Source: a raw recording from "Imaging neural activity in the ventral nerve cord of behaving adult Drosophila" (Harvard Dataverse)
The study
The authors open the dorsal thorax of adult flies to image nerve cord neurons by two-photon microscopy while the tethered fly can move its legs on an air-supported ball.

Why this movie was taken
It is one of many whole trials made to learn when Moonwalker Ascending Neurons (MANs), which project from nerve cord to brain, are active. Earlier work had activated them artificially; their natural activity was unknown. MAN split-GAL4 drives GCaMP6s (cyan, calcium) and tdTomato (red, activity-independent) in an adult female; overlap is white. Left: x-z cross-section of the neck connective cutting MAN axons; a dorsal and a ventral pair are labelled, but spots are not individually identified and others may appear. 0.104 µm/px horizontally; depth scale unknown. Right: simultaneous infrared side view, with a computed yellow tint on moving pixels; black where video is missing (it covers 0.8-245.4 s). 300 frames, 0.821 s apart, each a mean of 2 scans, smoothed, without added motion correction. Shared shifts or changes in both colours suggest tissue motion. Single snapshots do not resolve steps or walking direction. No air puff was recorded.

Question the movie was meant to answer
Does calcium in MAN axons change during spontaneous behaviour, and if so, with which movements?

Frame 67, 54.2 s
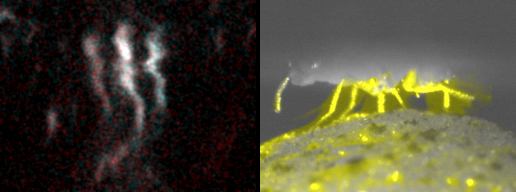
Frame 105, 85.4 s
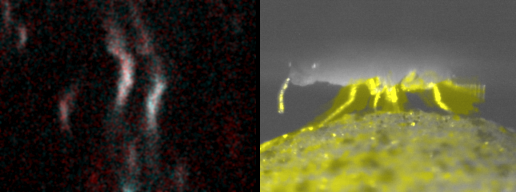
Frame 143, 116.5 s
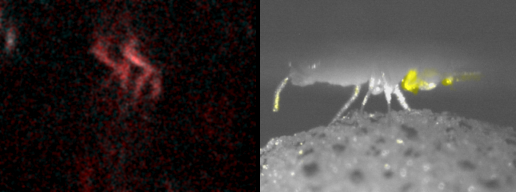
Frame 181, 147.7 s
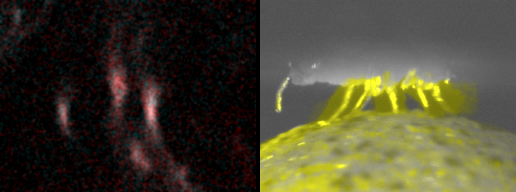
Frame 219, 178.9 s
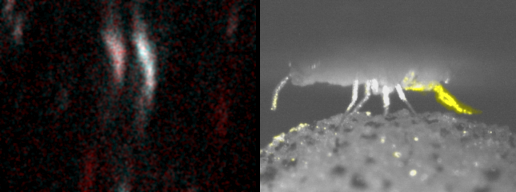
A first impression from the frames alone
Firing clusters at the end of bouts, as if linked to stopping. Seen: calcium rises sharply as the ball slows or stops at about 73.9, 164.2, 171.5, 178.1 and 190.4 s, and then only decays in the pause. Inference: the neurons may carry a halt, braking or reversal signal to the brain, or report the leg loading that stops the ball. The background links MANs to backward walking; a braking role would be a distinct reading, since stopping an inertial ball requires a force against its motion. Established elsewhere: ascending neurons that take part in halting exist in Drosophila. Rises without a stop (about 194 and 228 s) show that stopping is not the only trigger.

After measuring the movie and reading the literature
Neurons fire while moving; stop link seen once
In 1 of 4 recordings of flies on a ball, nerve fibres running from nerve cord to brain were more active as walking ended than during the rest of walking, but this was not seen four minutes later in the same fly or in two other flies, so a general "stop" signal is not supported.

Moonwalker Ascending Neurons carry information from the fly's nerve cord to its brain. The first reader noticed calcium rising as the ball came to rest, then decaying, and suggested a halt or braking signal.

What cannot be tested here comes first. One side-view snapshot per 0.8 s gives neither walking direction nor braking force, the scan averaging blurs the order of firing and stopping, and nothing was silenced. Cause is untested.

The rises exist. The calcium ratio of the main axon pair increases strongly at four of the five named times and slightly at the fifth. Red also brightens at stops, which exaggerates the picture, but the effect survives a red-only mask and regression on red.

The list is a selection. This movie has 20 clear stops, 8 with an event within one frame; 27% of 33 events lie near a stop against 20% by chance (p=0.13). Mean activity at stops nevertheless exceeds within-bout activity, by 0.26 SD (p=0.067) or 0.57 SD (p<0.001) depending on the motion threshold. I take this as a real association in this trial.

It was significant in 1 of 4 movies. The same fly four minutes later and two other flies show no excess at clear stops (-0.22 to +0.20 SD). At the lower threshold, 60 pooled stops give 0.01 SD (-0.15 to 0.18). Against my reading, with the higher threshold and brief interruptions included all movies pooled do show an excess (0.17 SD, 0.05 to 0.31); the three others alone do not (0.04, -0.12 to 0.21). Activity in the last two bout frames also exceeds mid-bout in two movies. Small effects below about 0.3 SD could have been missed.

What is seen in 4 of 4 movies is higher activity when the ball moves than when it does not, falling to about zero from the third frame of rest. Decay in the pause is then expected and is not evidence of a stop command.

The source paper ties these neurons to six-leg pushdown on the ball, and a later study to pushing and backward walking. A lower ball precedes activity in two of three flies, but not significantly in the fly of this finding, so pushdown is only inferred for its events.

A braking role is an existing guess, and other ascending neurons do halt flies. In three flies and four movies, a general stop signal is not supported; a trial-specific one is not excluded.

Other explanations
1. Halt or braking command to the brain (about 5%). For: excess in 1 of 4 movies. Against: absent in 3 of 4; 12 of 20 clear stops here have no nearby event. Causal test not possible here.

2. Stop-related report of leg loading or bracing, in some trials (about 15%). For: same excess; published pushdown coupling; ball-height link in 2 of 3 flies. Against: no ball-height link in this fly and no ball depression at the named stops.

3. Backward walking or reversal at stops. Untestable here; published MAN encoding includes backward walking. About 10%.

4. Tissue motion or processing alone (about 5%). Red rises at stops, but the excess survives a whole-region ratio, a red-only mask and red regression. Averaging of 2 scans and 0.8 s frames blurs the order of firing and stopping, but would not create ratio doublings.

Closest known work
Nearest, PMC6197219 (opened; source): same neurons and data; reports pushdown coupling. Differs: no alignment to walking stops in the passages read. What is left as new is only the stop excess in 1 of 4 movies.

PMC10076225 (opened, search passages): MANs show encoding of pushing and backward walking and weaker encoding of forward walking, which often co-occurs with pushing. Agrees with movement-linked activity; stops not singled out in those passages.

PMC11446846 (opened, search passages): BRK ascending neurons cause halting through a 'brake' mechanism. Different neurons (six, one per leg neuromere).

PMC7710706 and PMC6097840 (not opened, abstracts only): MDN circuits; different neurons.

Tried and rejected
First ball-height measure (side-column gradients) was too noisy on the right; replaced by a circle fit, whose fit residual in the fly 4 movie is poor (2.0 px). My earlier single-lag p values for ball height ignored lag choice; with that allowed for, fly 1 is not significant. First power estimate was biased because it added events to the observed activity; redone. The fixed-window side-spot ratio fell at stops (-0.29) and is not a usable control, since its window does not follow tissue motion.

